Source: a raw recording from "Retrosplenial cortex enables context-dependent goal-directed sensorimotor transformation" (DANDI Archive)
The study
Thirsty head-fixed mice learn to lick for water within 1 s of a 3 ms deflection of one whisker, but only during one of two background noises, which alternate every 20 trials. Licking after a 10 ms tone is always rewarded. The authors ask how context changes the flow of cortical activity from sensation to movement.

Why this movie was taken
It is one of many task recordings, not chosen for what it shows. Awake male mouse RD056 (P67), left dorsal cortex through the cleared skull, widefield; single cells are not resolved. GCaMP6f in layer 2/3 excitatory neurons (line inferred) brightens with population calcium; blood volume and movement also alter brightness. One dF/F panel, black -0.9% to white +4.2%, minus each pixel's 25th percentile, no haemodynamic correction. Anterior right, lateral up, midline at bottom; top right corner is outside the brain. 200 frames, 0-29.85 s, about 0.15 s each (15 raw frames averaged), so faster events blur. Pixels 27.8 µm, enlarged 2x. Pink noise throughout (whisker not rewarded): whisker deflection 2.9 s; no-stimulus trials 12.5 and 23.2 s; no lick response in any. Other movements are not listed.

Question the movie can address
Does cortical brightness change around the whisker deflection, the no-stimulus trials or at other times, and where?

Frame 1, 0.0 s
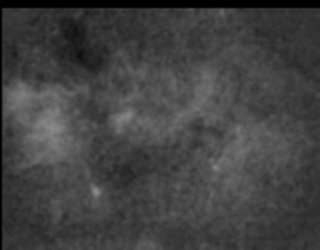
Layer 2/3 excitatory neurons across the left dorsal cortex are being viewed as populations, with GCaMP6f reporting their pooled calcium, including that in their dendrites and axons. From other work, a whisker deflection reaches the barrel cortex through brainstem and thalamus within tens of milliseconds. Activity then spreads to secondary somatosensory and whisker motor cortex, and, when the mouse licks, to frontal and tongue-jaw motor areas. Here pink noise signals that the whisker is unrewarded, so the deflection at 2.9 s probes what sensory activity remains when no lick follows, and the later no-stimulus trials show what cortex does without input.

Now, before any stimulus, cortex is in a low, uneven state of ongoing activity. Posterior cortex, probably visual and neighbouring association areas, is moderately raised, while a small focus and a faint curved band stand out in the central region, probably somatosensory cortex. Medial frontal cortex is only slightly elevated, and a posterolateral strip is lowest. This patchiness fits spontaneous activity or unlisted movement in an awake mouse, but blood volume could contribute, and the tiny medial spots could reflect vessels. One frame cannot separate these, nor tell whether activity is rising or falling.

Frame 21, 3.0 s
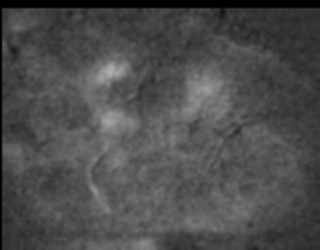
Whisker input has probably just reached cortex: around 0.1 s after the deflection, two compact populations in lateral-central cortex rise together by about 2%. The more medial lies close to the expected place of whisker barrel cortex and the more lateral at secondary somatosensory cortex. In trained mice one whisker deflection likewise evokes two focal responses, in primary and secondary whisker cortex (PMC8285666), so thalamic drive followed by local and corticocortical excitation is the likely cause. The bright patch in front of them, probably tongue-jaw somatosensory cortex, is less specific, because it was already raised at 1.1 and 2.0 s.

Before the deflection, ongoing activity kept shifting. Posterior cortex faded by 2.0 s. At 2.1 s a posterolateral population, probably auditory, fired strongly together with a large medial-central patch, perhaps limb or trunk sensorimotor cortex; the auditory burst faded within about 0.5 s and the medial-central one by 2.9 s. Input therefore arrived in a changing cortex.

Medial and frontal areas are now mildly and diffusely raised, without a distinct whisker motor focus. The mouse may have moved or startled, since paired light and dark vessel edges indicate that the brain shifted. The earlier tiny medial spots lie on or beside these vessels, supporting a vascular origin.

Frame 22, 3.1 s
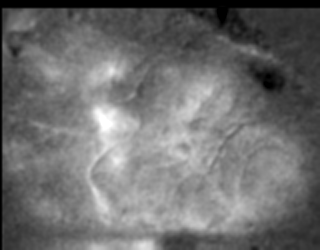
The whisker-evoked response has probably grown and been joined by a much wider cortical activation, about 0.25 s after the deflection. Probable barrel cortex rises most, from about 2% to the display limit, while probable secondary somatosensory cortex, lateral to it, climbs only to about 3%. Recurrent excitation within barrel cortex, driven directly by thalamus, would favour that difference.

Medial and frontal cortex rises broadly, with weaker increases posteriorly, and tongue-jaw somatosensory cortex rises nearly as much as whisker cortex. Other work found a brief suppression of tongue-jaw cortex after a whisker deflection in trained mice, smaller when they failed to lick (PMC8285666), but none is visible here. Sensory spread through corticocortical axons could contribute, but no isolated whisker motor focus stands out, so face or body movement and arousal are strong alternatives. No lick response follows, so this frontal rise does not by itself mean a lick.

Blood flow normally changes more slowly than this. Brain displacement is still a concern: vessel edges have sharpened, a dark patch has appeared at the frontolateral margin, and the strengthened curved band has a dark border.

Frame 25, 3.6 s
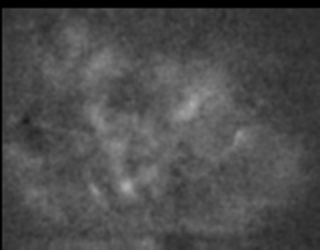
The cortex is coming down quickly from the burst after the whisker deflection, and the central strip fades in sequence from barrel cortex toward the midline. Probable barrel cortex weakens first, from 3.1 s, and has lost about two thirds of its peak by 3.6 s. The population just medial to it holds until 3.5 s, then drops. A third, still more medial one was raised from 3.1 s but peaks only at 3.5 s and now outlasts both. Probable secondary somatosensory cortex, lateral to barrel cortex, fades too. A single focal whisker response would not predict the late medial focus. It may be limb or trunk somatosensory cortex, driven by body movement after the deflection, although activity spreading through local axons could also contribute.

The frontal elevation largely subsides without a distinct tongue-jaw motor focus, consistent with the absent lick response. As it remained moderate at 3.3 s after most vessel edges had disappeared, displacement alone does not explain it, though it probably exaggerated the 3.1 s peak. The curved band shrank to a short segment, so it was probably mostly vascular. The oblique patch in tongue-jaw somatosensory cortex is now among the brightest tissue. It had risen about fourfold since just before the deflection and decays more slowly than barrel cortex, as face movement would produce.

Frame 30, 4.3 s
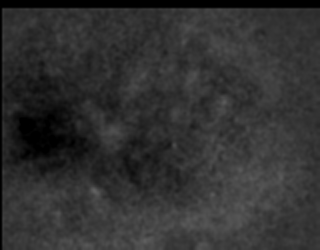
Cortex now moves from the fading burst into a trough, with two regions falling below their usual low level. Posterior cortex, probably visual, starts darkening at 3.6 s and keeps deepening to the display floor by 4.2-4.3 s. Medial-central cortex follows, dipping clearly from about 4.1 s, after the last focus there has disappeared.

Loss of excitatory drive or active inhibition could silence these neurons. Dilating vessels are a serious alternative: blood absorbs light and typically peaks a second or two after activity. That suits the medial-central dip, which follows strong activity at 2.1-3.5 s, better than the posterior one, where the preceding rise was weak.

The decline is not uniform. The patch in tongue-jaw somatosensory cortex broadens forward and laterally at 3.8-3.9 s while a posterolateral patch, probably auditory, also brightens, then both collapse by 4.2-4.3 s. Continued face movement may have driven the first, and a sound made by that movement the second, though shared excitation is possible. Medial frontal cortex stays faintly raised.

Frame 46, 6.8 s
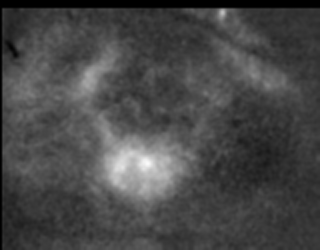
Cortex leaves its trough and enters a strong new activation with no stimulus, so whisker input cannot be its immediate cause. The trough first widens, joining posterior to central cortex by 4.8 s, probably including the barrel cortex candidate. That timing, nearly 2 s after the burst, strengthens the blood-volume explanation centrally, although reduced firing remains possible. Recovery is patchy: posterolateral and anterior populations rise from 5.1 s, while posterior cortex stays low until about 6.0 s.

Medial-central cortex then switches on quickly, with two foci at 6.3 s merging into one large, bright population by 6.8 s. It resembles the 2.5 s patch, so this is probably limb or trunk sensorimotor cortex driven by movement. Sharp vessel-like marks at the lateral margins suggest the brain shifted too, making the frontolateral band doubtful. A narrower posterolateral strip also brightens, while central-lateral cortex stays low and part of frontal cortex darkens. These opposing changes argue against a uniform arousal or blood signal; local inhibition may contribute.

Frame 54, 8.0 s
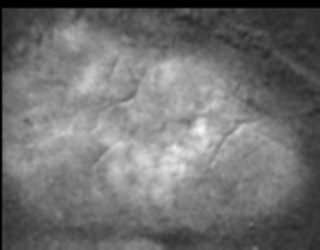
The cortex switches from intense local activation to a shared, widespread rise. Medial-central neurons are driven to the display limit by 7.2 s, then fall steeply by 7.5 s and nearly blend into their surroundings by 7.8 s. GCaMP6f itself decays within a few tenths of a second, so firing probably dropped sharply. Two lobes separate at the peak and again during the fall, so my "one population" at 6.8 s was probably adjacent limb or trunk maps, perhaps driven by a brief movement. A compact oblique population at the posterior edge of secondary somatosensory cortex, the posterolateral strip of 6.8 s, peaks with them at about 3.5% and fades more slowly. It may be a second limb field sharing the same input. A small anterolateral extension also outlasts the lobes.

As the foci fade, frontal and central-lateral cortex reverse their earlier lows and brighten together by 7.8 s, further at 8.0 s. Common neuromodulatory or thalamic drive during movement or arousal is likely. Few vessel edges show at 7.8 s, so displacement alone does not explain the rise, but sharp edges at 8.0 s may exaggerate the later part. The frontolateral band disappears by 7.2 s as vessel edges change, supporting its doubtful origin.

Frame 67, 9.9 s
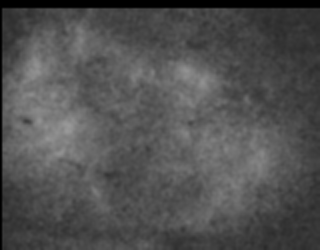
The widespread activation peaks and then winds down over more than a second, with different populations letting go at different times. Central-lateral cortex joins the medial-central foci at 8.2 s, when most vessel edges have gone, so displacement does not explain the shared rise I questioned at 8.0 s. Medial-central neurons quieten first, by 8.6 s, while a strip between central and posterior cortex intensifies, shrinking to a focus by 9.0 s. Posterior cortex, probably visual or association, then brightens locally at 9.6 s as the rest declines.

This fall is slower than GCaMP6f decay alone, so firing probably wanes gradually as movement or arousal subsides. By 9.9 s central cortex is lowest, ringed by modest posterior, frontal and anterolateral activity. Its dip follows the local peaks by one to two seconds, again fitting delayed blood-volume absorption, perhaps with reduced firing. The anterolateral patch resembles the one in front of barrel cortex around 3 s, suggesting a population repeatedly engaged without whisker deflection.

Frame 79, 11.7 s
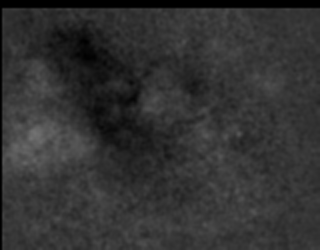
The cortex moves from the waning activation into another trough, well before the no-stimulus trial at 12.5 s. Frontal and anterolateral activity fades first. A central low, visible from about 10.2 s, then joins a posterolateral one that deepens quickly after 11.1 s, forming an oblique strip near the display floor by 11.7 s. The strip borders cortex that was most active around 8.6-9.0 s, so delayed blood-volume absorption is plausible, but the fast final fall suggests that reduced firing contributes too. The patch in front of barrel cortex also becomes a small dip, one to two seconds after its own activity.

Posterior cortex, probably visual or association, holds out longest, so this is not a uniform withdrawal of drive.

One compact population beside the strip brightens at 10.5 s, fades by 11.1 s, returns at 11.4 s and is nearly gone at 11.7 s. Such brief, local repeats fit neuronal bursts better than blood flow. It is probably somatosensory cortex, perhaps driven by small limb or face movements.

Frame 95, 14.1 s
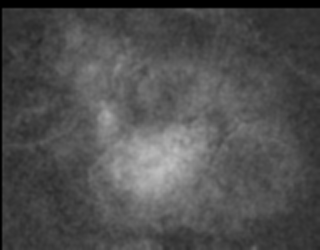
Cortex stays mostly in its trough through the no-stimulus trial at 12.5 s, then enters another strong activation by 14.1 s. Small populations take turns beforehand. Tongue-jaw somatosensory cortex holds faint foci at 12.2 and 13.3 s. A small population at the edge of auditory cortex brightens at 12.6-12.8 s, then a compact focus in barrel cortex and weaker medial-central patches at 12.8-12.9 s, gone by 13.3 s. These follow trial onset, but they reach only about 1% and such brief bursts also occurred before it, so they are weak evidence of a trial response.

Posterior cortex is still modestly active at 13.2 s, then drops to the display floor within about 0.3 s and is lowest by 13.7 s. So fast a fall from an active state fits a shared pause in firing better than delayed blood absorption. Meanwhile a posterolateral population, probably auditory and secondary somatosensory, expands.

Between 13.7 and 14.1 s, medial-central neurons switch on together, barrel cortex returns at about 2% without a deflection, and most of cortex lifts. This resembles 2.1 and 6.8 s, so limb or trunk sensorimotor drive during movement is likely. Newly visible vessel lines suggest that the brain shifted, which may exaggerate the broad rise more than the medial-central peak.

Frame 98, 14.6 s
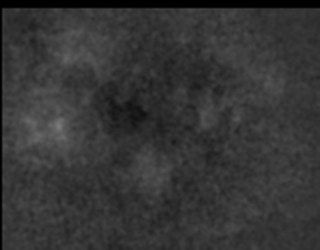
Cortex drops out of the burst within about half a second, and its strongest activity shifts from medial-central to posterior populations. The broad rise and the focus in barrel cortex have largely faded by 14.3 s, along with the vessel lines, so brain shift probably inflated the former. The medial-central core outlasts those lines, supporting real neuronal activity. It contracts through 14.4 s and is only faint at 14.6 s, a fall close to GCaMP6f's own decay, so firing there probably stopped abruptly, as when a brief limb or trunk movement ends.

Posterior neurons, probably visual or association, brighten from 14.3-14.4 s and hold a small focus by 14.6 s. Posterior cortex also brightened late at 9.6 s, so this may be a recurring sequence, perhaps driven by changing arousal or vision.

Central-lateral cortex, including barrel cortex, keeps falling from its 14.1 s peak and passes below its usual level by 14.6 s. Because the decline is steady over about half a second, ending activity and delayed blood absorption from earlier bursts could both contribute, and inhibition need not be invoked.

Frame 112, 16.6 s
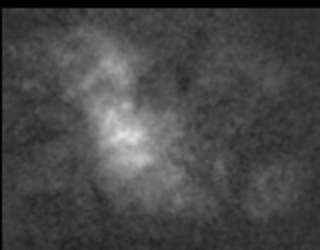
Cortex spends almost two seconds split between an active posterior side and a quiet centre, then reverses abruptly with no stimulus. The central low, which includes barrel cortex, widens by 14.8 s while posterior neurons, probably visual, and posterolateral neurons, probably auditory, brighten. They sharpen into two foci by 15.6 s, joined by a brief one in tongue-jaw somatosensory cortex, and all weaken by 15.9 s. Two new small posterior foci peak at 16.2 s, and by 16.4 s they are fading beside a faint medial-central one.

By 16.6 s an oblique strip switches on from secondary somatosensory cortex through barrel cortex to medial-central cortex, including tissue among the darkest at 16.4 s. Barrel and secondary somatosensory cortex each gain about 2% within 0.15 s, nearly the jump that followed the deflection, although no whisker was deflected by the apparatus. Blood volume cannot reverse this fast, so these neurons probably fired together, through self-generated whisking, whisker contact or shared thalamic and recurrent excitation. The low was therefore no lasting loss of excitability, though absorption may have deepened it. The brightest core, just medial to barrel cortex, probably spans parietal and trunk or limb somatosensory cortex. A faint medial frontal patch rises too, perhaps through long-range connections. No strong paired vessel edges accompany the strip, so displacement is an unlikely explanation.

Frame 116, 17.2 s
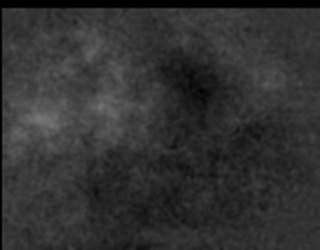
Cortex shuts down the spontaneous burst within about 0.6 s, from medial to lateral, and its strongest remaining activity shifts to posterior populations. The medial-central end of the strip fades first, at 16.8 s, along with the medial frontal patch. The core just medial to barrel cortex halves in about 0.3 s, close to GCaMP6f's own decay, so firing there probably stopped abruptly as shared excitation ended. Barrel and secondary somatosensory cortex fade more slowly and remain modestly raised at 17.2 s, so their firing probably wanes over about half a second rather than stopping at once.

Posterior neurons, probably visual or association, brighten from 17.1 s into a modest focus. This resembles 14.3-14.6 s and strengthens the idea of a recurring sequence, although its driver is unknown.

Tongue-jaw somatosensory cortex, in front of the strip, sinks well below its usual level between 17.0 and 17.2 s, and medial-central cortex dips too. The orofacial tissue had not taken part strongly in the burst, so reduced firing, perhaps with inhibition, is more likely there than delayed blood absorption, though blood could still contribute.

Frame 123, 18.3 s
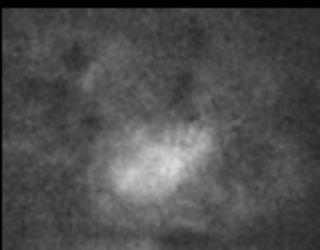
Cortex passes from its posterior-active state through an abrupt posterior silence into another medial-central burst with no stimulus. Posterior neurons, probably visual or association, stay moderately active until 17.6 s and fade by 17.7 s. By 18.0 s a large posterior territory is at the display floor, yet most of it has recovered by 18.1 s. Blood volume is unlikely to reverse that fast: in a GFP recording from another mouse, brightness changed by at most about 1% in 0.15 s. This therefore probably reflects a brief synchronous pause in firing, perhaps through inhibition, although movement could contribute. Tongue-jaw somatosensory cortex is low at the same time.

As posterior cortex darkens, barrel cortex, lying between the two lows, brightens. Activity then spreads forward and medially with a broad rise at 18.1 s, and by 18.3 s it concentrates in a strong, two-lobed medial-central population while barrel cortex fades. Corticocortical excitation could carry this sequence, but staggered thalamic drive would look similar. The lobes resemble those at 7.2 s, again suggesting limb or trunk maps engaged by movement. Light and dark patches along the midline suggest that brain shift may inflate the broad rise, but hardly the compact core.

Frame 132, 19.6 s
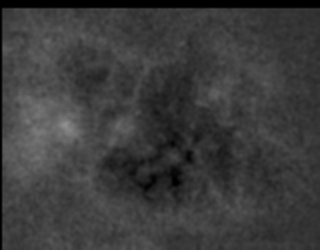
Medial-central neurons drive a second, stronger wave, then fall quiet, and blood probably darkens the tissue they occupied. The burst contracts at 18.4 s, then regrows and spreads through both lobes to the display limit at 18.8-18.9 s, consistent with renewed limb or trunk drive. Faint vessel edges at 18.8 s fit movement but are too slight to explain the core. Brightness roughly halves by 19.2 s and is lost by 19.5 s, so firing probably dropped sharply after the peak.

A dark, branching pattern appears in the same territory by 19.5 s and deepens by 19.6 s. It looks vascular and lacks bright partner edges, so dilating vessels are more likely than displacement. This is the clearest support so far for blood absorption after activity. Central-lateral cortex darkens more diffusely without having been strongly active, so reduced firing may contribute there.

A compact focus at the medial edge of barrel cortex outlasts the burst and fades by 19.6 s. Posterior neurons have brightened steadily since 18.9 s and stand out at 19.6 s as the rest declines, which again fits the recurring medial-to-posterior sequence.

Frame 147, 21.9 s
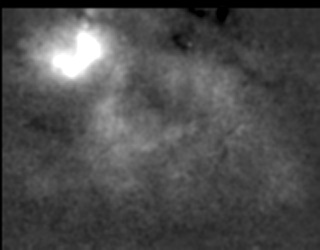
A posterolateral population fires suddenly and almost alone, climbing from near baseline at 21.6 s to the display limit by 21.9 s. It lies behind and lateral to barrel cortex, where auditory cortex is expected, and its two joined lobes suggest neighbouring auditory fields. The same place fired at 2.1 s, then together with medial-central cortex. An unlisted sound could drive it, as no trial starts until 23.2 s, but spontaneous recurrent excitation is possible. Shift marks at the lateral margin cannot explain so strong and compact a rise.

Before this, barrel cortex brightens by itself at 20.1 s, then central neurons go abruptly dark across a wide territory, including barrel cortex, by 20.4 s and partly recover by 20.7 s. As in the 18.0 s posterior low, this speed favours a brief shared pause in firing, on top of slower blood absorption. During recovery medial frontal cortex brightens briefly near the whisker motor area, together with barrel cortex, as whisking could produce. At 21.3 s barrel cortex switches on again with a narrow bar just medial to it, though a vessel could shape the bar. By 21.6 s central and anterolateral populations form a broad ring, probably with movement or arousal, and brain shift may sharpen its curved band.

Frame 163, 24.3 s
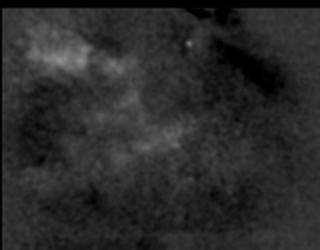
The posterolateral population, probably auditory cortex, stops its intense burst within half a second but does not fall silent. The drop from the display limit by 22.4 s is close to GCaMP6f's decay, so most firing probably ended abruptly. A smaller core then keeps re-firing, with peaks at 22.8, 23.4-23.6 and 24.0 s, and is still modestly active at 24.3 s, probably through continuing sound input or recurrent excitation. The second peak follows the no-stimulus trial's onset at 23.2 s, but a nearly equal one came before it, so it is weak evidence of a trial response. Unlike medial-central cortex after 18.9 s, this core shows no dark vascular dip, though persisting calcium could mask one.

The central ring breaks up by 22.4 s, leaving weak, shifting activity. One compact focus near barrel cortex at 23.9 s fades by 24.3 s, resembling earlier spontaneous bursts. Posterior cortex gradually darkens without strong local activity beforehand, so reduced firing is plausible.

A frontolateral band darkens from 22.6 s and widens markedly by 24.3 s; its elongated shape favours a vessel or brain movement over neuronal silence. No distinct frontal activation appears, consistent with no lick response.

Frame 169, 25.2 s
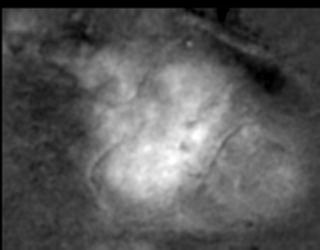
Somatosensory cortex enters one of the movie's strongest and widest activations, about 2 s after the no-stimulus trial began and without a deflection. A band through secondary somatosensory and barrel cortex brightens at 24.4 s, then partly fades by 24.8 s. It recovers at 24.9 s, spreads into a central dome by 25.1 s, and within the next 0.15 s medial-central populations reach the display limit, with tongue-jaw somatosensory cortex at about 3% and barrel cortex at about 2%. Such simultaneous engagement of probable limb, trunk, face and whisker maps fits vigorous body and face movement, amplified by recurrent excitation; the early whisker band could mean that whisking came first.

Medial frontal cortex rises more moderately, plausibly through sensorimotor connections; with no lick response, it need not mean licking. Posterior cortex stays low, arguing against uniform arousal.

Sharp vessel edges and a bright line beside the dark frontolateral band indicate brain shift at 25.2 s, which may inflate the final jump, but the dome precedes most of these edges. Meanwhile the probable auditory core largely fades by 24.8 s, despite a small rebound at 24.9 s.

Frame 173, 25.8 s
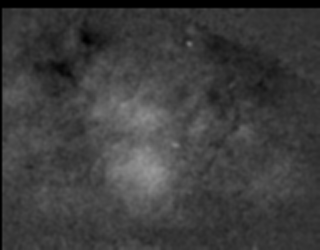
Somatosensory cortex reaches its peak and then shuts down over about half a second. Medial-central neurons, probably limb and trunk maps, saturate the display across a broad core at 25.4 s, while tongue-jaw somatosensory and medial frontal cortex also brighten. Several vessel edges weaken at this moment, so brain shift explains less of the peak than I feared at 25.2 s.

Firing then probably drops quickly across these maps, as when a movement ends, because the fall is only slightly slower than GCaMP6f's own decay. Frontal tissue is near baseline by 25.8 s, while a medial-central core and, more weakly, barrel cortex and its medial border remain raised. The core's longer visibility may simply reflect its higher peak. No broad dark dip replaces it yet, as expected if blood absorption lags.

A compact population at secondary somatosensory cortex also peaks at 25.4 s and fades. It lies in front of the auditory territory, which stays near baseline, so shared limb, trunk or whisker input is a likelier drive than sound. Two dark patches behind it are probably vascular. Posterior cortex regains its usual low level as the burst ends, so its earlier low may have included inhibition.

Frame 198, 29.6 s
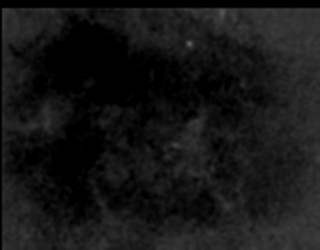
Cortex runs through further strong activations without a stimulus, then falls into the movie's deepest and widest low. Medial-central neurons, probably limb and trunk maps, recover as an oblique band by 27.0 s, fall back at 27.3 s and burst to about 3% at 27.6 s. As that burst begins, posterior cortex drops to the display floor at 27.4 s and recovers within about 0.15 s, another brief pause. Clear paired vessel edges at 27.6 s support body movement, though they make the finer pattern unreliable. After a partial lull at 28.4 s, medial-central neurons re-engage by 28.9 s together with barrel cortex and secondary somatosensory cortex, which start first, at 28.8 s. Whisking combined with body movement could link these areas, as could shared thalamic or arousal drive.

By 29.6 s almost all of cortex is dark, deepest across the secondary somatosensory cortex that had just been active and the auditory territory behind it. Tissue outside the brain barely changes, arguing against dimming light. The fast reversal suggests a shared pause in firing, while blood absorption built up over closely spaced bursts probably deepens it. The posterolateral patches I called vascular at 25.8 s merge and spread by 26.4 s, so delayed absorption or reduced firing probably contributed there.

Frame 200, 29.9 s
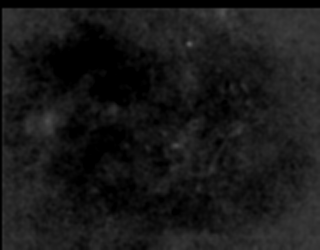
Cortex passes the bottom of its wide low and starts to recover, unevenly. The silence deepens first, at 29.7 s, spreading forward from posterolateral into central-lateral cortex, including barrel cortex. It then lifts partly by 29.9 s, both there and in the strip between posterior and central cortex. Recovery within about 0.15 s suggests that some neurons resume firing, although slight brain shift, marked by a thin vessel-like line in front of central cortex, could contribute. Probable secondary somatosensory and auditory cortex stay at the display floor, as expected if blood absorption still masks their fluorescence after the 28.9 s burst.

Posterior neurons, probably visual or association, form a small focus at 29.7 s that persists at 29.9 s. It stands out mainly because the surroundings are so dark, so it only weakly supports the recurring shift from medial to posterior activity.

Across the movie, the strongest bursts need no deflection. The sharp paired rise of barrel and secondary somatosensory cortex at 3.0 s is nevertheless the largest joint step those two areas make, with only 16.6 s close, so a whisker response is probable, while the wider activation at 3.1 s cannot be separated from movement or spontaneous activity in one trial.

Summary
Layer 2/3 excitatory neurons receive thalamic and corticocortical input, and GCaMP6f reports their pooled calcium. Throughout this movie, dorsal cortex switches between local bursts, broad activations and lows, mostly without a stimulus.

After the deflection at 2.9 s, two foci at the expected places of barrel and secondary somatosensory cortex rise together at 3.0 s, and wider cortex, including tongue-jaw somatosensory cortex, follows at 3.1 s. Activity ends by about 4 s and a trough follows. Medial-central neurons, probably limb and trunk maps, burst repeatedly (2.1, 6.8-7.2, 14.1, 18.3-18.9, 25.2-25.4, 27.6 and 28.9 s), perhaps with body movement. Many bursts fade within about 0.5 s, only a little slower than GCaMP6f itself, so firing probably dropped sharply. Barrel cortex is also active without a deflection (14.1, 16.6, 20.1, 21.3, 25.2 and 28.9 s). A posterolateral population, probably auditory, fires at 2.1 s and almost alone at 21.9 s.

Lows seem to have two sources: fast, reversible ones suggest reduced firing, while slower ones, such as the vessel-shaped dip at 19.6 s, suggest blood absorption. The deepest low, at 29.6-29.9 s, probably combines both.

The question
Partly. Brightness clearly changes after the deflection: barrel and secondary somatosensory cortex each gain about 2% at 3.0 s, then barrel cortex reaches the display limit with broad medial and frontal elevation at 3.1 s. The paired rise is the largest joint step of these two areas in the movie, and a recording from another mouse in the unrewarded context shows the same pair at the same delay, so it is probably whisker-evoked. One spontaneous event, at 16.6 s, comes close, so a single trial is not proof. The wider activation could be movement or arousal, since vessel edges indicate brain shift.

The no-stimulus trials show no convincing response. Brief foci at 12.6-12.9 s and the posterolateral rebound at 23.4-23.6 s resemble earlier activity, while the larger activations at 14.1 and 25.2 s came about 1.6-2 s after onset. The largest changes at other times were medial-central (7.2, 18.9, 25.4 and 27.6 s) and posterolateral (21.9 s). With one context and no licks, context effects cannot be tested.

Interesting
1. Posterior neurons often brighten as medial-central activity ends (14.3-14.6, 17.1-17.2, 18.9-19.6 and 25.6-26.0 s), but they fell after the bursts at 2.1, 3.1 and 28.9 s. This could reflect a return to visual or association processing after movement, or a travelling cortical wave. Confidence is low to moderate for the pattern and low for its cause. Burst-triggered averages across sessions, with face, body and pupil video, would test it.

2. Barrel and secondary somatosensory cortex switch on together at 16.6 s, about as sharply as after the deflection, and again more weakly at 28.9 s. Self-generated whisking or internal replay of a whisker-like state could explain this. Confidence is high for the event and low for its cause. Whisker video would separate them.

3. A two-lobed posterolateral population fires almost alone at 21.9 s and keeps re-firing until about 24.3 s. It could be auditory fields responding to an unlisted sound, or a spontaneous event. The event is certain; its position matches auditory cortex, but the cause is unknown. Tone mapping and a microphone recording would help; recurrence in silence would favour an internal origin.

4. Large territories go dark or recover within a few tenths of a second (posterior at 13.4, 18.0 and 27.4 s, central at 20.4 s). This suggests shared pauses in firing, perhaps through inhibition. A GFP recording from another mouse showed large slow swings, but no step much above 1% in 0.15 s. Confidence is moderate, because movement could contribute. Calcium-independent excitation imaging with motion correction, plus electrophysiology, could separate firing from blood and movement.

